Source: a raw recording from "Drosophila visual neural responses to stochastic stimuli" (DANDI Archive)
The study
The authors altered ion channel expression in single neuron types of the fly motion-detection circuit and asked how input timing relates to speed tuning. T4 (light edges) and T5 (dark edges) are direction-selective; T4 receives excitation from Mi1 and Tm3 and inhibition from Mi4 and CT1.

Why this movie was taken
It is one of many recordings comparing manipulated flies with genetic controls, not chosen for what it shows. This living female carries RNAi against the calcium channel cacophony in Mi4; the cells imaged are T4 and T5 in the optic lobe, by two-photon (930 nm), with GCaMP6f (brighter when calcium rises). Left: fluorescence. Right: dF/F against each pixel's 25th percentile in the clip, -67.1% (black) to +554.4% (white), dim pixels damped. The clip is 0-59.69 s, the first 780 of 12762 raw frames, 4 averaged per frame, assuming 13 Hz (series header says 3 Hz). Scale and stimulus times are not recorded. Frames appear already motion-corrected, so black margins and jumps may occur; 3 raw frames were moved back. Stripes or uniform flicker are probably stray stimulus light. No bleaching correction; orientation may be rotated or mirrored.

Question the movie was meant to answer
How do T4 and T5 calcium signals behave during a visual-stimulus session when cacophony is targeted in Mi4?

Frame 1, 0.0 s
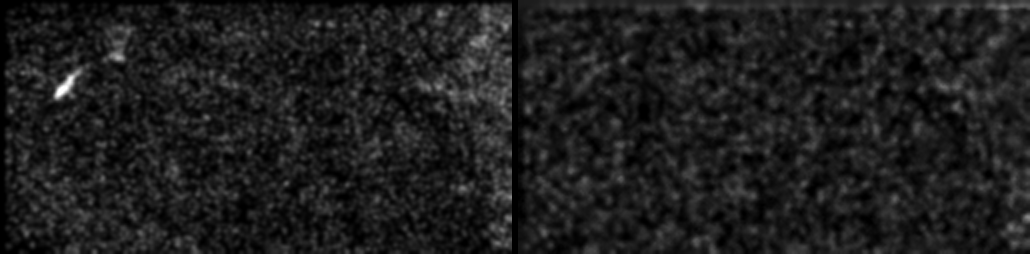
T4 and T5 neurons in this living fly are close to their resting calcium level as the clip opens. Their GCaMP6f signal is dim and grainy across most of the neuropil, and dF/F shows no coherent patch or layer above the noise. From other work, T4 dendrites in the medulla compare inputs from neighbouring points in space. Mi1 and Tm3 provide excitation, Mi4 and CT1 inhibition, and their relative timing and position favour one direction of a moving light edge. T5 does the equivalent for dark edges in the lobula, and both send axons to the lobula plate.

Cacophony is a voltage-gated calcium channel that supports transmitter release, so RNAi in Mi4 should weaken or reshape its inhibition of T4, while T5 lacks this direct input. The knockdown cannot be verified here, and this one fly has no control beside it.

One slender process with a smaller, fainter neighbour is much brighter than the rest, yet neither stands out in dF/F, so they are not above their own baseline now; they may be strongly labelled neurites or bright, non-responding tissue. A faint haze at the opposite side probably marks more labelled neuropil, but T4 and T5 cannot be told apart.

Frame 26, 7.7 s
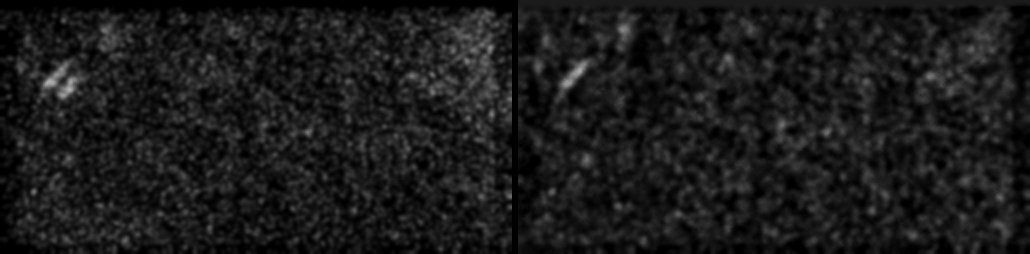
T4 and T5 stay near resting calcium throughout this interval. Their neuropil remains grainy. A streak beside the labelled haze comes and goes between about 4 and 7 s, but it appears while the tissue is shifting within the field and the smaller labelled neurite is fading, so it is more likely labelled tissue drifting into view or focus than a response.

The abrupt change at 7.7 s is probably the brain moving, not T4 or T5 firing. The bright process splits into two dimmer parallel strands, one near its old place and one alongside, while its smaller neighbour blurs. The dF/F streak lies on the displaced strand, where tissue that was dim at baseline has been replaced by a strongly labelled neurite. Averaging raw frames across a jump would produce this doubling. A second neurite filling with calcium is possible, but would not explain why the original dims at once. A muscle contraction or struggle by the fly could move the brain this way, though none is visible.

No effect of losing cacophony in Mi4 can be read from this event.

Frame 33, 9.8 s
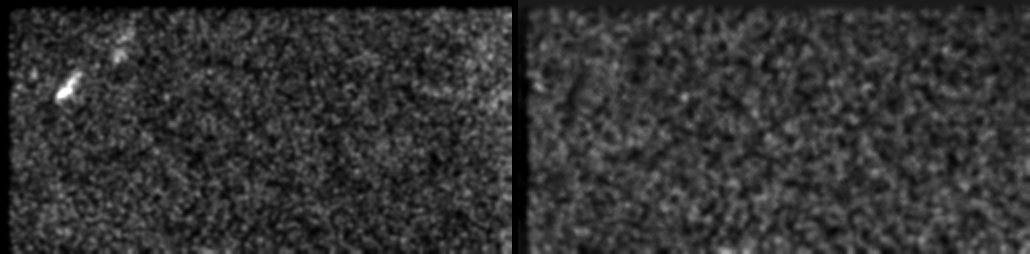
The brain settles back, and T4 and T5 show no calcium response. By 8.0 s the two strands are again a single bright process with its fainter neighbour, and the dF/F streak is almost gone. This supports the earlier reading of movement: a neurite that had filled with calcium would dim in place as the calcium was cleared, whereas here the doubled shape disappears along with the signal. A weaker streak along the process at 9.2 s is gone by 9.5 s, so it is more likely another small shift than firing.

From about 8.3 s the whole field begins to brighten, slowly at first and steeply from 9.2 s; by 9.8 s its median fluorescence has almost doubled, while the bright process does not stand out in dF/F. T4 and T5 activity should follow their labelled arbors, so this is probably stray stimulus light. If so, the display has been changing for more than a second without a neural response here, and the effect of cacophony RNAi in Mi4 remains untested.

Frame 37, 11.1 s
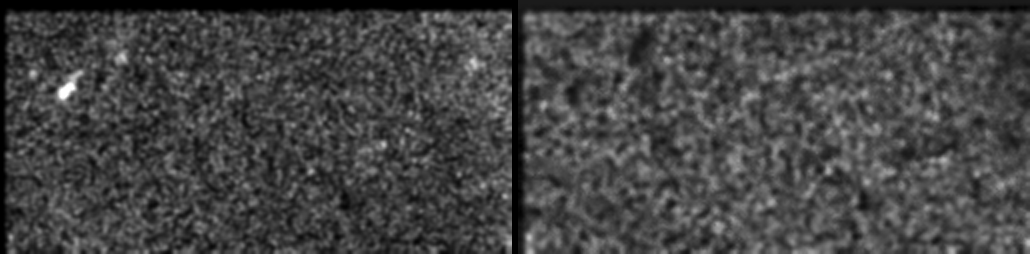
T4 and T5 still show no calcium response, while the field-wide light keeps climbing: median fluorescence grows by about another third between 9.8 and 11.1 s, steeply at first and then more slowly. The smaller neurite now stands out as a dark patch in dF/F from 10.5 s, and the bright process and the labelled haze also tend to lag behind their surroundings. Calcium entry should raise GCaMP6f fluorescence most clearly where the sensor is expressed. Light added evenly to every pixel does the reverse, because it is a large fraction of a dim baseline but a small fraction of a bright one. This strengthens the stray-light reading, and the display is probably still becoming brighter.

The smaller neurite also looks somewhat fainter, so a slight focus shift may deepen its dark patch; inhibition cannot be inferred from it. Bright specks in and near the haze at 10.5 and 11.1 s are too brief and isolated to call firing. If an edge is already moving on the display, these neurites are not visibly responding to it, and without a control that cannot be attributed to the Mi4 knockdown.

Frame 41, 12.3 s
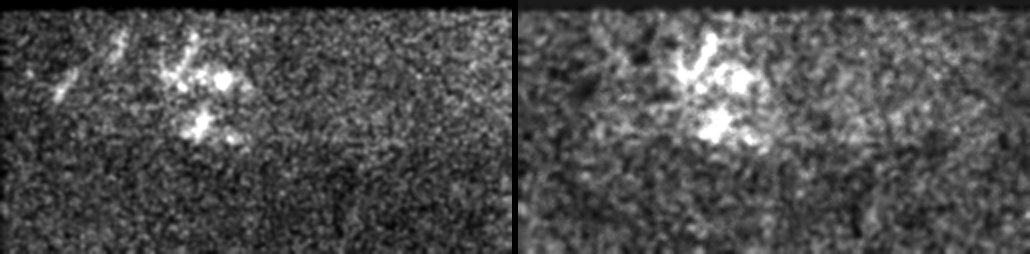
A local group of T4 and/or T5 neurites now fills with calcium, the first convincing response in this clip. A diffuse rise at 11.7 s may be its start. By 12.0 s a branched process and a neighbouring swelling stand far above baseline in dF/F, and by 12.3 s a second cluster has joined while the first stays bright. The long-labelled process keeps its place at 12.0 s, so brain movement does not easily explain the onset. It thins and dims at 12.3 s, however, so a small focus shift may contribute to the later pattern.

Depolarization has probably opened calcium channels in these cells. Because the optic lobe maps visual space, the staggered clusters could reflect a moving edge reaching neighbouring receptive fields, or cells with different delays. The background now divides into brighter and darker bands, suggesting changing stimulus light, but its timing is unknown. Neither T4 versus T5 identity nor an effect of Mi4 cacophony RNAi can be assigned.

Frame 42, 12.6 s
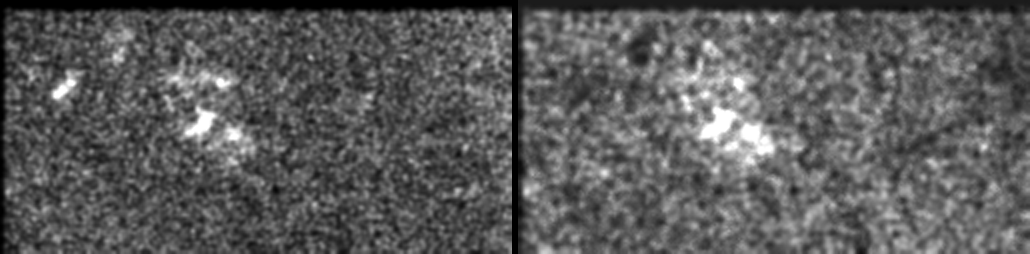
Calcium activity is passing through the T4/T5 neurites in sequence. The first group, the branched process and its swelling, falls from far above baseline at 12.3 s to less than half that signal, in scattered remnants, at 12.6 s. The second cluster stays high, and the weak spots beside it become strong dF/F patches, extending activity farther from the first group and deeper into the neuropil. The early cells have probably repolarized and are clearing calcium while neighbours depolarize.

This strengthens the idea of an edge crossing adjacent receptive fields, since neighbouring columns view neighbouring points in space. Cells with different response delays could produce the same order, and the stimulus is not recorded. The long-labelled process is compact and bright again in its old place, so focus probably shifted slightly and may exaggerate the first group's loss. One cluster fading, one holding and one rising is still hard to explain by movement alone.

If 13 Hz is right, the first group's signal halves in about a quarter of a second, close to the decay of GCaMP6f itself in dendrites (about 0.28 s in hippocampal neurons, from PMC5138832). The fall therefore need not reflect unusually fast calcium clearance, and no kinetic effect of the Mi4 knockdown can be read from it.

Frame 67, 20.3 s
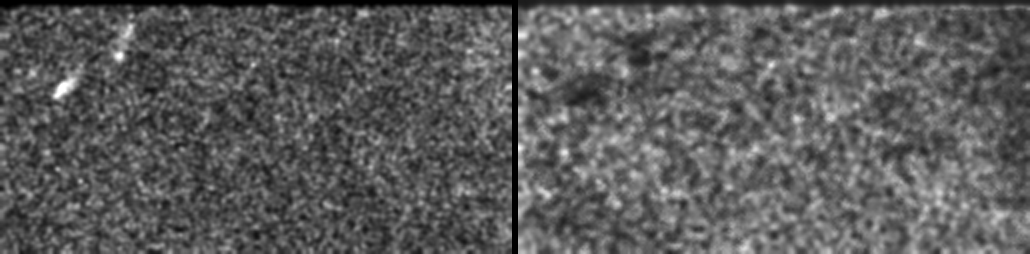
The wave moves on to a deeper group of T4/T5 neurites before it dies out. As the clusters seen at 12.6 s fade, a weak, diffuse patch rises still deeper in the neuropil, is clearest at 13.2 to 13.5 s and is gone by about 14 s. This continues the order of the earlier groups, from the margin inward, as expected if one edge is crossing successive receptive fields. No second burst is evident through 20.3 s, so these cells have probably repolarized, closed their calcium channels and pumped calcium out. At rest they can hardly be seen, so low baseline fluorescence here does not mean that responsive neurites are absent.

The long-labelled process and its smaller neighbour stay bright in place but dark in dF/F against a background that levels off just after the wave, so the probable stray light is now steady. The smaller neurite is clear at 15.1 and 20.3 s yet still dark in dF/F, which weakens the earlier focus-shift explanation. If the display is still lit, steady light alone is not driving these cells. That would fit motion-selective neurons after an edge has passed, though a still or non-preferred stimulus is equally possible. One brief response cannot reveal an effect of Mi4 cacophony RNAi.

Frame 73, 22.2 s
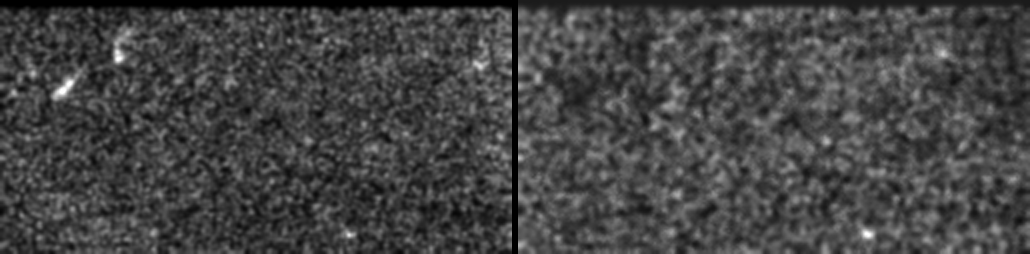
T4 and T5 stay near resting calcium for most of this interval, while the probable stray light fades. From about 20.9 s, dF/F falls gradually across the field, and the dark patches over the bright process and its smaller neighbour almost vanish by 22.2 s, although both neurites remain bright and in place. Their calcium need not have changed: removing an even added light lowers dim pixels proportionally more than bright ones. This is the reverse of the earlier rise and supports the stray-light reading over inhibition.

At 22.2 s a small spot far from these neurites becomes bright in both fluorescence and dF/F. It may be the start of calcium entry into a T4 or T5 neurite, perhaps as the display darkens or an edge arrives, but one compact spot in a single frame could be noise. Even if real, it cannot be assigned to T5 simply because light is falling, and it says nothing yet about Mi4 cacophony RNAi.

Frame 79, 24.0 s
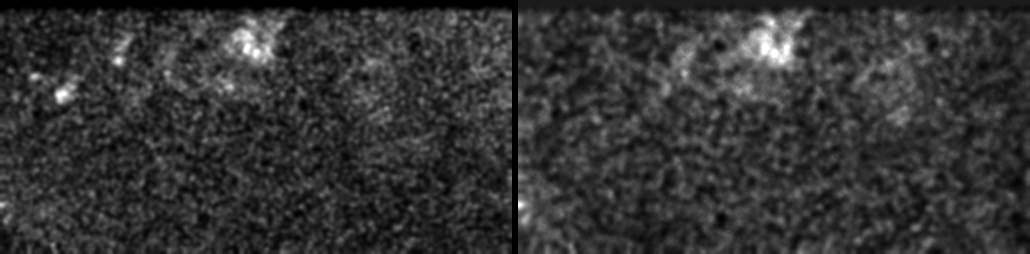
A second group of T4 and/or T5 neurites now fills with calcium, after resting activity until about 23.1 s. A thin, straight neurite beside the long-labelled process rises faintly in dF/F at 23.4 s and is still visible at 23.7 s, when weak diffuse patches appear farther along the neuropil. By 24.0 s one lobed cluster, indistinct from its surroundings a second earlier, is far above baseline, with a weaker arc beside it, a faint patch toward the haze and the first hint of activity at the deep edge on the side of the long-labelled process. These neurites have probably depolarized and opened calcium channels. The long-labelled process becomes more compact but holds its place, so a slight focus shift may contribute but hardly explains the cluster.

The isolated spot at 22.2 s is gone by 22.5 s and was probably noise. The added light has lost more than half of its earlier height and is still falling slowly, so the display is probably part-way through darkening rather than already dark. A moving dark edge driving T5 would fit, but a light edge driving T4 is not excluded, and the role of Mi4 cacophony remains unresolved.

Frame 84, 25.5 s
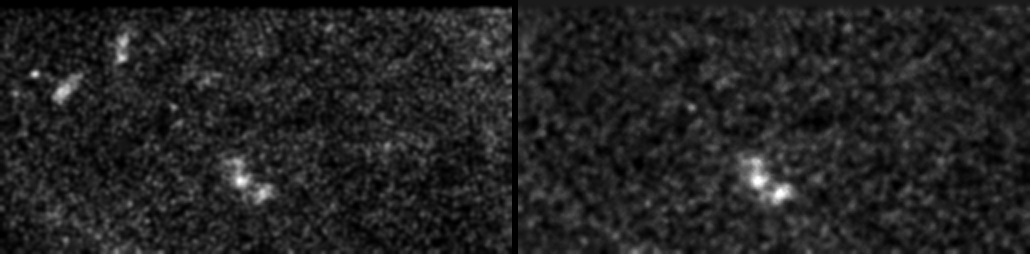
Calcium activity is sweeping through the T4/T5 neuropil, with successive groups of neurites filling and then clearing. The lobed cluster fades from 24.3 s as a slanting neurite extending from it, toward the long-labelled process, brightens; that neurite fades in turn by 24.9 s. Weak bands then appear deeper in the neuropil, and a new two-lobed cluster rises from 25.2 s to far above baseline at 25.5 s. On the haze side, a diffuse patch gives way to a band farther in at 24.6 s, which also fades. A third group, at the deep edge below the long-labelled process, is brightest at 24.3 s and mostly gone by 25.2 s. The long-labelled neurites barely move, so brain movement cannot explain this order.

A moving edge crossing neighbouring receptive fields is now the better explanation, and the two roughly parallel inward advances may be two retinotopic layers viewing the same edge; the third group shows no clear direction. The background keeps dimming, as expected if a dark edge is covering the display, which would favour T5, though this is a guess. Without a control, it cannot show what losing cacophony in Mi4 changes.

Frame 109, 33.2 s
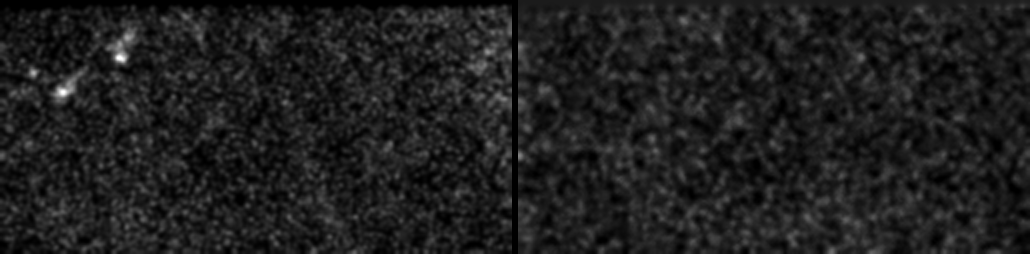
T4 and T5 return to resting calcium and stay there. The two-lobed cluster, far above baseline at 25.5 s, is lost in the noise by 26.8 s, and no other group is clearly active in the moments shown through 33.2 s. Those neurites have probably repolarized and cleared their calcium. The long-labelled neurites keep their places, so a lasting focus shift is unlikely to explain the loss.

The added light is low from 26.8 to about 32.0 s, and the haze and a faint band deeper in the neuropil are easier to see although neither rises in dF/F; they are probably weakly labelled arbors at rest. If the display is dark, holding it dark does not drive these cells, just as the earlier sustained light did not. This fits neurons that signal moving edges rather than brightness itself. A slight diffuse rise at 33.2 s may be light returning. The rapid return to rest cannot be tied to Mi4 cacophony RNAi.

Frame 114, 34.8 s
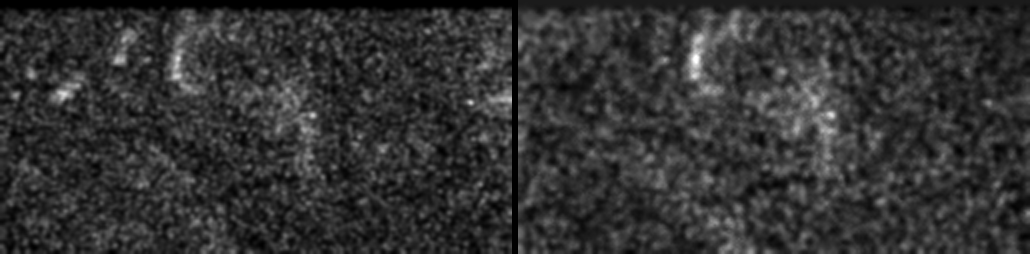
A third wave of calcium activity now crosses the T4/T5 neuropil after about eight seconds with no clear activity. A diffuse patch deep in the neuropil rises at 33.5 s, condenses and brightens through 34.2 s, then spreads toward the margin by 34.8 s. In parallel, a slanting neurite near the long-labelled process fills from 33.8 to 34.2 s and is mostly gone by 34.5 s, just before a hooked neurite nearer the margin rises far above baseline. A small curved patch at the margin, close to the labelled neurites, also rises from 33.8 s, peaks at 34.2 s and is gone by 34.8 s. The long-labelled process smears slightly at 34.8 s but holds its place, so movement cannot explain this order.

Two parallel advances again fit one edge seen by two retinotopic regions, and the early curved patch may belong to a third. This time both advances run from deep toward the margin, whereas groups appeared progressively deeper in the waves near 12 and 25 s, so the edge may be moving differently or other T4/T5 subtypes may be responding. The background rises by 34.8 s, suggesting a light edge and T4, as a guess. Robust activity does not show whether Mi4 inhibition is reduced.

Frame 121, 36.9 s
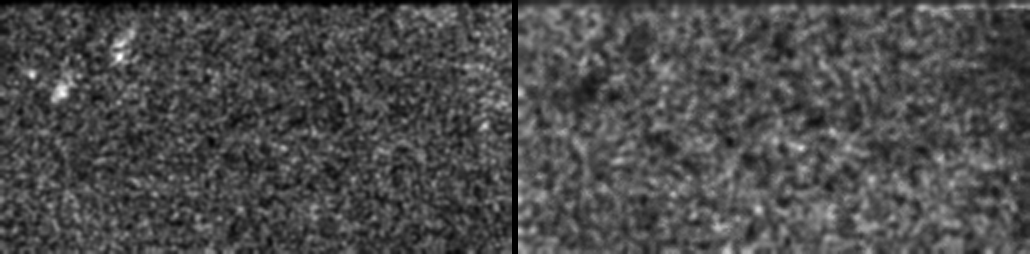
The third wave leaves the T4/T5 neuropil, and the neurites return to resting calcium. The hooked neurite, far above baseline at 34.8 s, is a broken remnant by 35.1 s, while the diffuse patch beside it weakens and its remaining signal lies closer to the margin. A faint slanting band deeper in the neuropil, already above baseline at its deepest end at 34.8 s, lengthens at 35.1 s and dwindles back to that end by 35.7 s. It is weak, but may be another group of T4/T5 arbors seeing the same edge. The long-labelled neurites stay in place, so these losses probably reflect repolarization and calcium clearance.

The field-wide light grows only slowly as the wave fades, then climbs steeply from 36.3 to 36.9 s, and the long-labelled neurites and the haze turn dark in dF/F again, as in the first bright period. Light still growing as calcium falls fits a bright edge that has passed these receptive fields but is still filling the display. This modestly favours T4. Whether Mi4 knockdown alters the response remains unresolved.

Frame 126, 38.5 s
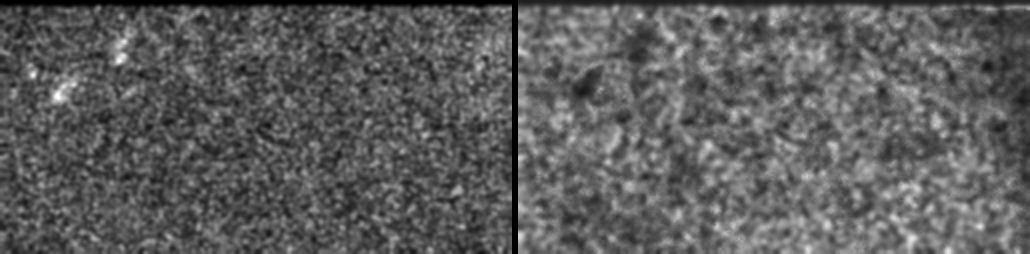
T4 and T5 remain near resting calcium after the third wave, while the probable stray light goes on rising by about a quarter, steeply to 37.5 s and more gently until it levels off near 38.5 s. No group of neurites rises coherently in dF/F. The long-labelled process and its smaller neighbour stay bright and in place, but their dark dF/F patches become clearer by 38.2 to 38.5 s, and the haze also lags. As in the first bright period, this fits even light added over a bright baseline, rather than inhibition lowering calcium.

A small spot deep on the haze side shows at 37.5 s and near the same place at 38.5 s, but not clearly between and without a clear dF/F rise. It could be a weakly labelled neurite or noise, so it is not counted as firing.

The display has therefore probably been brightening for most of this interval without driving these cells, which again suggests that T4 and T5 do not signal overall brightness. It does not show that Mi4 inhibition is intact, because without motion in their receptive fields T4 may receive too little excitation to reveal its loss.

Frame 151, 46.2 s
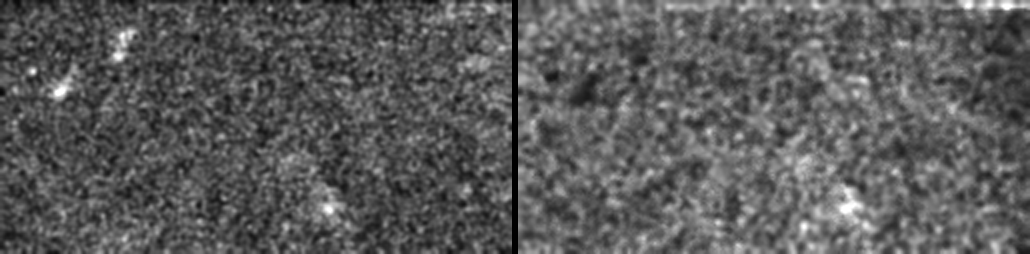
T4 and T5 stay near resting calcium through about 44.9 s, then a fourth response begins at the deep edge of the neuropil. A few spots there at 45.2 s grow into a cluster by 45.5 s, which is brightest at 45.8 s and is still well above baseline, though weakening, at 46.2 s. By then a weaker, diffuse patch has appeared beside it, farther from the deep edge. These are probably neighbouring arbors filling next, so the activity seems to be starting inward from the edge of the field toward the opposite margin. The long-labelled neurites hold their places, so movement hardly explains a new cluster.

The probable stray light is still close to its full height when the cluster appears, with dark patches over the labelled neurites, and drops visibly only at 46.2 s. The response therefore starts just before most of the dimming. Responses have now come near two brightenings and two dimmings, with quiet plateaus between, which fits alternating light and dark edges. A dark edge driving T5 is therefore the better guess here. T5 lacks direct Mi4 input, so this response would be a poor test of the knockdown.

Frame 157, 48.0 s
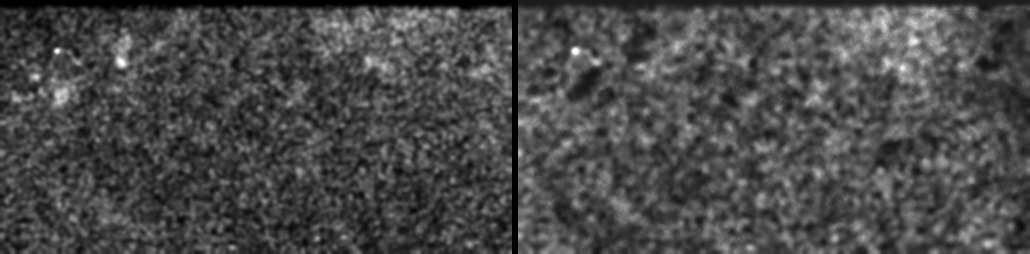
A fourth wave of calcium activity crosses the T4/T5 neuropil from its deep edge toward the margin. As the cluster of 46.2 s fades, a diffuse band rises farther toward the margin and gathers into a two-lobed cluster at 46.8 s. Activity then reaches a ring-like group at 47.1 s and, after a weaker moment, a broad patch at the margin near the haze at 47.7 s, which is already fading at 48.0 s. A short neurite nearer the long-labelled process fills from 46.5 to 46.8 s and is lost by 47.1 s, and a separate patch at the deep edge below that process is active from 46.5 to 47.1 s, near where a patch lit up at 24.3 s. Neighbouring cells are probably depolarizing in turn as an edge crosses their receptive fields.

The added light falls overall, which still modestly favours T5. However, this wave runs toward the margin like the third, which came with brightening, so direction alone cannot separate T4 from T5.

A thin streak beside the smaller labelled neurite at 47.7 s and a new spot at 48.0 s coincide with blurring of these neurites, so they are probably a small brain shift. The Mi4 knockdown remains untested.

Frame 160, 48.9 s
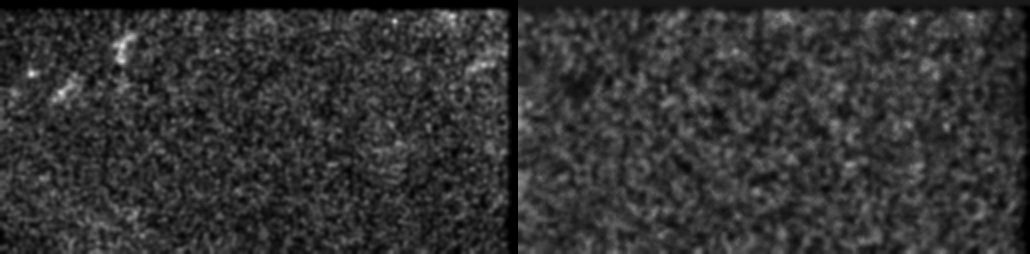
The fourth wave ends, and the T4/T5 neurites return to resting calcium. The broad patch at the margin near the haze is still above its surroundings at 48.0 s, almost level with them by 48.3 s and lost in the noise by 48.6 s. Falling background light would lower the whole field, but the patch also loses its contrast with neighbouring tissue, so these cells have probably repolarized and are clearing calcium.

The probable stray light keeps dropping to 48.9 s after the wave has gone, and the haze and a faint deeper band become easier to see without rising in dF/F. This mirrors the third wave, when light kept rising after calcium fell, and fits a dark edge that has passed these receptive fields while still covering the display. T5 stays the better guess.

The spot beside the labelled neurites vanishes as they regain their shape, which is compatible with a brief brain shift. An isolated spot elsewhere at 48.3 s is gone by 48.6 s and was probably noise. The Mi4 knockdown remains untested.

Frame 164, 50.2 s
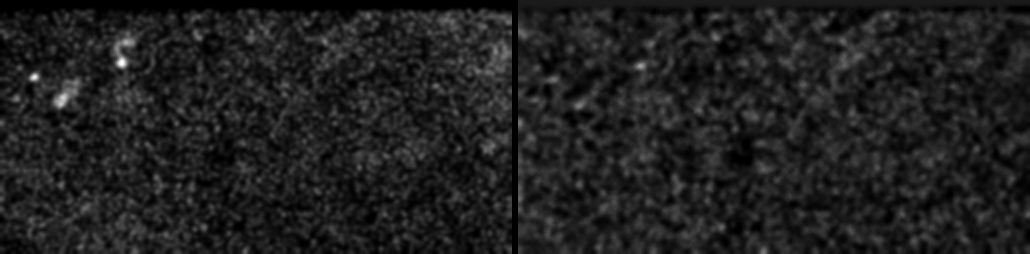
T4 and T5 stay near resting calcium after the fourth wave, while the probable stray light keeps falling through 50.2 s. No group of neurites rises coherently in dF/F; the field simply darkens. A small spot deep in the neuropil, away from the long-labelled neurites, rises at 49.8 s but is gone by 50.2 s, so it was probably noise.

The long-labelled neurites keep their places, and the dark dF/F patch beside them, still visible at 49.5 s, is lost as the background drops. At 50.2 s they look sharper and carry faint dF/F flecks. Loss of added light explains the vanished patch, and a slight return to focus may explain the flecks better than calcium entry.

The light has now gone on falling for more than a second after the wave ended. This again suggests that T4 and T5 respond to an edge crossing their own receptive fields, not to overall dimming. This silence says nothing about Mi4 knockdown.

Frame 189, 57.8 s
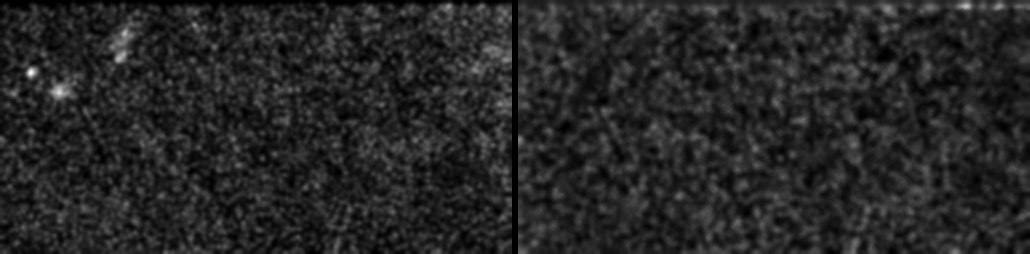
T4 and T5 stay near resting calcium through a second dim period, with no group of neurites clearly active in the moments shown. The field-wide light falls a little further after 50.2 s and stays low to about 56.6 s, leaving the long-labelled neurites and the haze visible but level with their surroundings in dF/F. The flecks on the labelled neurites are gone by 51.4 s, so they were not lasting calcium entry. Quiet in both dim periods and both bright ones supports the view that these cells signal moving edges rather than steady brightness.

A faint mid-neuropil patch at 54.2 s and a compact spot at 56.6 s are not sustained, so neither counts as firing. The bright rim in dF/F is probably tissue shifting into a formerly empty margin.

By 57.8 s the background rises slightly, as at 33.2 s before the third wave, so light may be returning. A thin streak near the labelled neurites could be a neurite beginning to fill, but is barely above noise. This silence cannot test Mi4 knockdown.

